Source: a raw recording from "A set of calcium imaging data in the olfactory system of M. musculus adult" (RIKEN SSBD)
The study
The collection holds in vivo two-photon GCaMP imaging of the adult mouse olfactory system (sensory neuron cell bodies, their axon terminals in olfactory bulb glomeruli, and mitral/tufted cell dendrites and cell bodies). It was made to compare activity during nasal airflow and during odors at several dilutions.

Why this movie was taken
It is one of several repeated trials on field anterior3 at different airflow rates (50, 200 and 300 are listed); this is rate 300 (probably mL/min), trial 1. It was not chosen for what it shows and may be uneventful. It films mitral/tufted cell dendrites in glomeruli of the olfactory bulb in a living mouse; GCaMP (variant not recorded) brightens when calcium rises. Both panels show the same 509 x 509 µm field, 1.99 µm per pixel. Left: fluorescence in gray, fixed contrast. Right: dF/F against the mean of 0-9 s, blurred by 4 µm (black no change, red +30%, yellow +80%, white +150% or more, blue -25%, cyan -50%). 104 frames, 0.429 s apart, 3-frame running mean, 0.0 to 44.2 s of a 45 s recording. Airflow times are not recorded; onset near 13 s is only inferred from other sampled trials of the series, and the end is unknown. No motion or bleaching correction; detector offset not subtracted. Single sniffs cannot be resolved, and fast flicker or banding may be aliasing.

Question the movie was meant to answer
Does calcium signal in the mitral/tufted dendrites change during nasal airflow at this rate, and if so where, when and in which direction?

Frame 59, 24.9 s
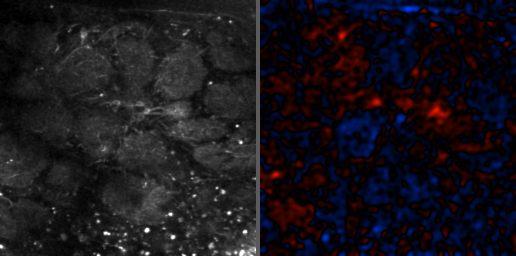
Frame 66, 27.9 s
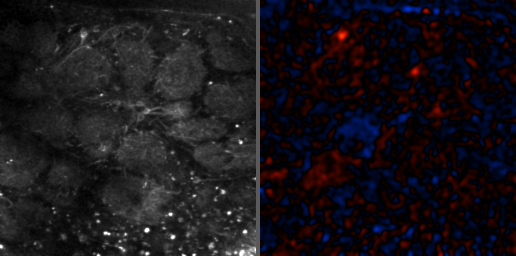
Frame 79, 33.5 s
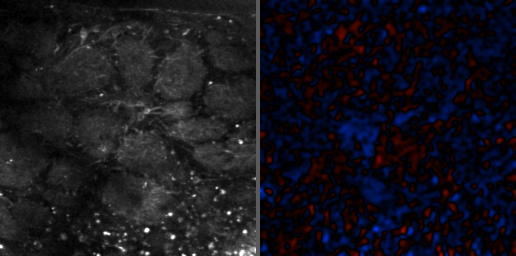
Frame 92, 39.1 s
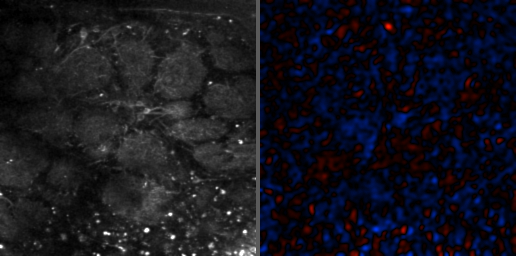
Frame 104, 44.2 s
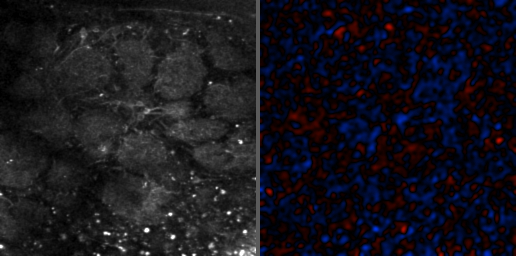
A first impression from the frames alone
A strongly excited glomerulus falls below rest after the response and barely recovers in almost 20 s. In the frames, the lobed tuft is among the strongest responders. From 24.9 s it becomes a dip of about -7 to -10% that fits its outline, and it is still about -6% at 44.2 s. The middle upper-row dip recovers by about 27 s, while most other tufts settle near rest. My earlier notes record the same dip in repeat trials and at other rates. Inference: depressed sensory terminals or reduced ongoing input fit better than brief GABAergic inhibition or afterhyperpolarization, which should end sooner. Local blood-volume absorption or a local focus change is not excluded.

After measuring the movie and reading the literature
One glomerulus dims long after strong airflow response
In one imaged field of a mouse's smell centre, one cluster of nerve-cell branches lights up during nasal airflow and then, in all five trials at the two higher rates, stays dimmer than before for about 20 seconds while the other measured clusters return to near rest; why is untested.

What could not be tested comes first. There is no airflow-free trial, no calcium-insensitive channel and no way to correct axial movement, so the cause of this dip is inferred.

What is seen: nasal airflow excites most mitral/tufted tufts in this field. One central tuft brightens by 228%, then, as the field falls at about 24.5 s, drops about 10% below its pre-airflow level and is still at -7% at the end. The decline follows its outline: -1% in the 3 px outside, -7% in the first 3 px inside. None of 407 equal-shaped placements elsewhere falls below -5.0%. In-plane registration leaves it unchanged, and the three-frame averaging is far too short to create it.

The lasting dip appears in five of five trials at 200 and 300, at -6 to -17%, one of them used to draw the region. The single rate-50 movie is equivocal: -1.3% in the same window, an earlier dip, and a baseline already falling.

Falling below rest is not unique to this tuft; staying there is. Its small lower lobe dips by 4-10% at 25-27 s in all five trials, and a right-hand tuft by 5-11% at rate 300, but both are near rest by 27-35 s. 'Barely recovers' is also too strong: against control tufts about half the deficit is regained in four of five trials, a quarter in 300_2. Slow field-wide dimming accounts for the difference.

Strong excitation alone is not the cause: a tuft reaching about +290% ends within +1 to -7% of rest, and peak and after-level are uncorrelated across the field.

The best reading is that this tuft has ongoing activity which is lost after the response. Between trials its pre-airflow level varies more than its floor (CV 3.2% against 1.5%, five trials), and its fluctuations shrink in five of six movies, the largest median reduction of 11 tuft regions. Against this, fluctuations grew in 200_1, two other regions also narrowed, and a pixel test could not separate calcium loss from dimming. Local absorption and axial movement therefore remain possible.

Where the activity is lost is untested. Minutes-long adaptation in M/T glomeruli has been placed in sensory neurons whose terminals still transmit (PMC4585128), favouring reduced receptor-neuron firing over the first reader's depressed terminals. Sustained inhibition is open.

The nearest paper read, PMC6597857, reports suppression of M/T calcium below an ongoing level, even by clean air, but phasic and in single cells. What is left is a long version in one glomerulus of one field, small but repeatable. The source paper could not be read; the file name points to its Figure 1E.

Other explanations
1. Sustained inhibition in the bulb: 15%, untested. For: neighbours stay active; the tuft at (70,168) rises 13-26% at 26.5-35 s. Against: the dip is near full depth at 25-26.5 s, before most of that rise, and outlasts it.
2. Afterhyperpolarisation or calcium/indicator undershoot: 10%. For: follows strong excitation; brief dips in the lower lobe and, at rate 300, the right tuft look like such undershoots. Against: the R tuft (about +290%) is only +1 to -7% afterwards in the 200/300 trials; no relation of depth to peak.
3. Local blood-volume absorption: 8%. For: time scale; the pixel test does not exclude it. Against: edge within about 3 px (6 um), no vessel shape, floor not proportional to pre-level (n = 5 only).
4. Local axial movement or focus change: 7%, cannot be tested here. For: drift of 0.2-0.45 px; structural contrast in the tuft falls to 63-84% in the 200/300 trials. Against: abrupt onset at the end of the response, repeats, other tufts spared. Contrast also falls in some controls, so it is not diagnostic.
5. Bleaching or slow field-wide drift: real but about 1-4%; it does explain part of the apparent non-recovery.
6. Baseline choice: rejected as sole cause (0-9 s and 1.3-12.5 s agree). Higher pre-level goes with a deeper dip (r = 0.91), but pre-level is a term of depth, so this is partly built in.

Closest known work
Nearest, PMC6597857 (passages read): M/T GCaMP signal suppressed below baseline, also by inhaling clean air, with detection depending on baseline activity. Same: airflow alone can lower M/T calcium from an ongoing level. Differs: phasic, per inhalation, in single cells.
PMC4585128 (passages read): M/T glomerular GCaMP2 in anesthetized mice; 30 s odor lowers later odor responses (70% at 1 min, recovered by 6 min), attributed to sensory neurons because nerve stimulation still works. Same: long after-effect in M/T glomeruli. Differs: evoked response not resting signal; odor not airflow; longer exposure.
PMC11908152 (passages read): M/T glomeruli suppressed by odor in awake mice, attributed to inhibition. Differs: during odor, not after excitation.
PMC3610170 (passages read): M/T glomeruli, anesthetized and awake; no matching undershoot in the passages read.
PMC8127944 (keyword search): no match.
PMC6175855, PMC5719977, PMC3578271 (not opened; abstracts only).
Odor 'afterimage' work recalled from memory was not available (PMC3761593).
Left as new: a roughly 20 s, single-glomerulus fall below rest after airflow excitation, in one field.

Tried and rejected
In-plane motion, random placement, baseline window, undershoot proportional to excitation and rebound of the neighbouring tuft as sole causes.
Processing: the 3-frame running mean (about 1.3 s) cannot make a 20 s dip, but limits onset timing to roughly a frame or two. Undoing gamma 0.8 assumes that the stated display is exact. The unsubtracted detector offset makes true percentages larger, not opposite in sign. The dF/F panel, rendered separately from the same data, also turns blue here (panel blue 17 before, 62 at 26-35 s). The recording ends at 44.2 s, so full recovery is not seen.
Positive case: the same maps recover the neighbouring tuft's rise with opposite sign.
Undecided: pixel test of dimming against calcium loss. My earlier statement that the lower lobe simply stays near rest is withdrawn: it dips briefly.

